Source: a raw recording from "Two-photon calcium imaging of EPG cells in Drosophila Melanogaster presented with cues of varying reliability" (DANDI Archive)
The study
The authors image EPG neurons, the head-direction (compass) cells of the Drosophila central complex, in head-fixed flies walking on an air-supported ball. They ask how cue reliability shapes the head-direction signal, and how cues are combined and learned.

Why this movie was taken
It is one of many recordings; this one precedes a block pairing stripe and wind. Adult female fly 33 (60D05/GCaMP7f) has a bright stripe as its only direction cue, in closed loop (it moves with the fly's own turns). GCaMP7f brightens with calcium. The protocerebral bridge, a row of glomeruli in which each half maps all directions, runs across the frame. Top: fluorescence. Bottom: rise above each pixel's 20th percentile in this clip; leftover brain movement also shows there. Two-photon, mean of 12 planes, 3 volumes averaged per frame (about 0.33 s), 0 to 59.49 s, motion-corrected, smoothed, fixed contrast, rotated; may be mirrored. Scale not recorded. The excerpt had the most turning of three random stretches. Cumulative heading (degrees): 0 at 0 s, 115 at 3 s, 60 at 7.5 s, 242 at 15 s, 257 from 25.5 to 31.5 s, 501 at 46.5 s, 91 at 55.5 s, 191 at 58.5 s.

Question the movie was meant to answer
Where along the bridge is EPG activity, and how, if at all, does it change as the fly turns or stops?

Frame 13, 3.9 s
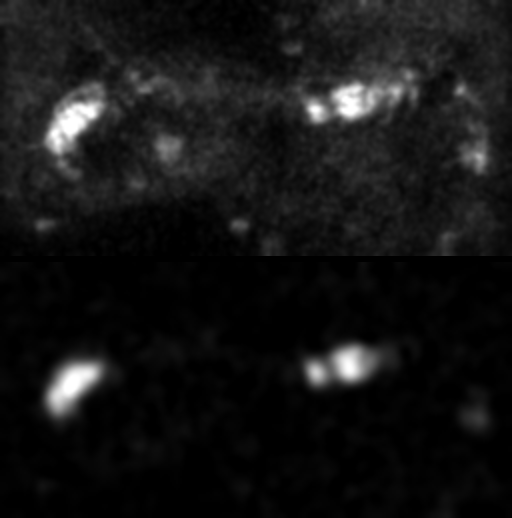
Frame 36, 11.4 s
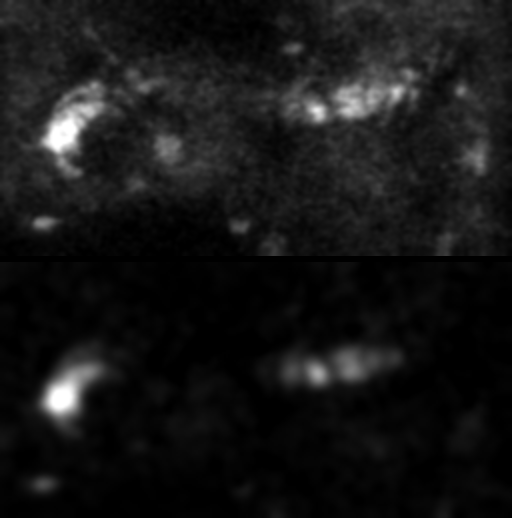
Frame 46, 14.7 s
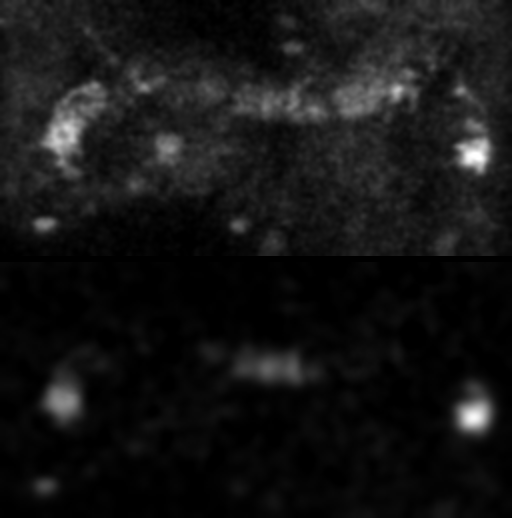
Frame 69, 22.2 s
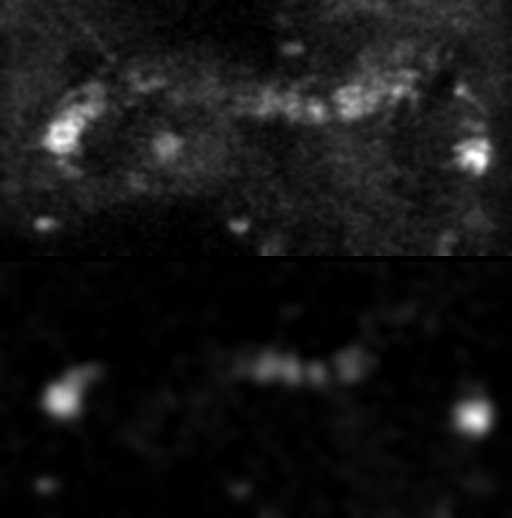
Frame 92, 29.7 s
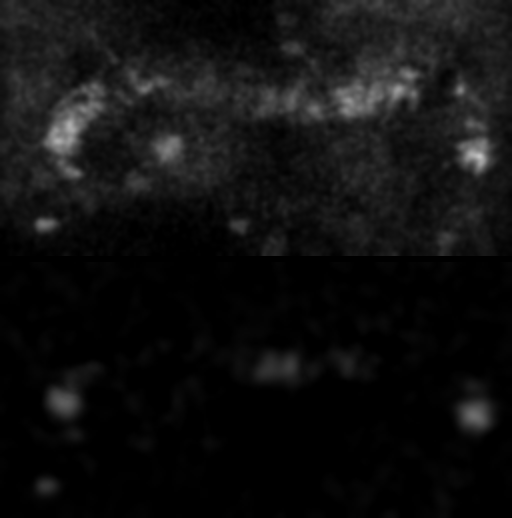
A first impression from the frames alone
Bump tracking may depend on ring position: sticky at the limb pair, responsive at the seam. Seen: with the bump at or near the limb pair, a return turn of about 50 degrees is ignored (3 to 4.5 s), another is largely untracked (39 to 42 s), the 43.5 to 46.5 s climb of 85 degrees moves it less than a bump width, and the fall after 46.5 s is under-tracked. Near the seam, swings of about 50 degrees (18 to 23 s) visibly move it back and forth. Both turn directions are under-tracked at the limb pair, which argues against a simple left-right gain difference. Inference: an uneven attractor, locally weak visual input, or the stripe being out of useful view at those headings. Counterexample: it also lags at 34.5 to 36 s away from the limb pair, and the first seam swing is late.

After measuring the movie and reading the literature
Fly compass lags, but not at one spot
In one minute of recording from one fly, the brain's compass signal moved too little or too late on several turns, but these lapses were about as common away from the suspected sticky spot on the ring (2 of 7 turns) as at it (3 of 8).

Tests against the claim first. Gain with and without the stripe, over the whole session and at full heading sampling, could not be run. The tests that could be run do not support a sticky spot.

EPG compass neurons carry a bump of activity that moves round the ring as the fly turns. The first reader proposed that it sticks at the limb pair (left limb plus inner right bridge) and responds freely at the seam. I traced and normalised the bridge and folded its halves into one phase; the halves agree to a median 8 deg.

Some of it is seen. At 3-4.5 s the fly turns back 48 deg and the bump moves 11; at 46.5-48 s, 55 and 8. At the seam, a 51 deg turn moves it 41.

The spatial rule is not. Of 15 large turns, the bump ignored 3 of 8 that began at the limb pair and 2 of 7 elsewhere; at zero lag this is 2 of 7 and 4 of 8. The ignored turn at 39 s began well away from the limb pair. The climb from 42 s is 114 deg of turn and 109 of bump; the fall to 51 s is 78 and 74, late rather than lost.

Gain is 0.55 at the limb pair and 0.62 elsewhere, with overlapping intervals. Against my reading: limb gain is lower in 112 of 124 settings, one with p=0.024; the turn at 9-12 s is also poorly followed; the same fly's later movie shows low limb gain at one lag (0.66 s), though not at shorter ones. A strong sticky spot would almost surely have been detected, a mild one usually not (36%).

The best account is loose tracking not tied to one position, in this one fly and minute. Its cause is untested. Weak responses to negative turns (4 of 6 ignored, against 1 of 9 positive) fit the same events, but were noticed afterwards, depend on lag and are absent in the two other movies where both directions could be compared.

Could processing have produced the impression? Partly. The plane average and fixed contrast let bright limb and inner-right glomeruli dominate, hiding shifts in dim ones; 1.5 s heading samples hide fast swings; and the minute was selected for turning. Frame averaging (0.33 s) is too short to create a lapse of 1.5 s.

The source measures looseness as offset variance; I found no gain by position there. PMC11537979 made that test in darkness and found no apparent dependence.

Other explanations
1. Strong sticky spot (about 5%). For: two ignored return turns start there. Against: lapses 3 of 8 vs 2 of 7; gain 0.55 vs 0.62; power 92-99% for a strong deficit.
2. Mild limb deficit (about 10%). For: direction of the difference in 112 of 124 settings; same-fly movie at lag 0.66 s. Against: 1 of 124 below p=0.05; absent in the same-fly movie at lags 0-0.33 s.
3. Stripe azimuth, e.g. stripe poorly visible (about 5%). Bump phase and azimuth are confounded in one clip. Gain by heading quadrant 0.65, 0.47, 0.56, 0.63 (n=7, 5, 4, 3), no clear pattern, too few to exclude. Panorama is 360 deg; one upper panel is missing on the right and black tape covers its back (this tape is described as reducing LED light reaching the detectors).
4. Turn direction (about 10%). For: lapses 4 of 6 negative vs 1 of 9 positive large turns at lag 0.33 s; gain 0.38 vs 0.68, p=0.077-0.085; p=0.047 at lag 0. Against: post hoc; p=0.59 at lag 0.66 s; absent in rec_15981951 and rec_15981995 (p 0.43-0.89).
5. Display, averaging or sampling (about 5% as the whole account). See full report.

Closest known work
Nearest: PMC11537979 (opened by keyword). It names bump speed that varies with ring position as a signature of a discrete attractor, plots residual bump velocity against bump orientation (Fig 1j, Extended Data Fig 2) and reports no apparent nonlinear integration. Same: EPG bump, fly on a ball, same test. Differs: darkness, ellipsoid body, five 20-min trials per fly. Left as new: only whether a stripe makes gain uneven, which this clip does not show.
PMC9286743 (opened by keyword): model whose bump fails to move for small angular velocities, worse with noisy weights; it cites such an impairment in flies. Speed-dependent, not position-dependent.
PMC5440168 (opened by keyword): P-EN response lags turns by about 0.13 s; model error grows diffusively.
PMC12321575 (source, opened by keyword): loose tracking as offset variance.

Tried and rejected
Corrections to my first version: limb gain is not always lower (112 of 124 settings), and one shifted-window setting does reach p=0.024. Three phase estimators for lag, two for gain; 1.5 and 3 s windows (3 s windows overlap, so their p values are optimistic); separate halves (limb/other 0.59/0.75 left, 0.51/0.56 right). Keeping the spin reverses the contrast (limb 0.58, elsewhere 0.19), since 54-55.5 s has heading -162 and bump +92; excluded because such fast turning cannot be followed at 1.5 s sampling. The bump's relocation at about 1.6-2.3 s (heading +82, bump -120 for 1.5-3 s) was also excluded. Reversals vs continued turns: p=0.19. Offset-error regression: correction term -0.12 per interval. The same fly's higher offset concentration later (0.89) is not used as evidence: its heading spans only 63 deg.

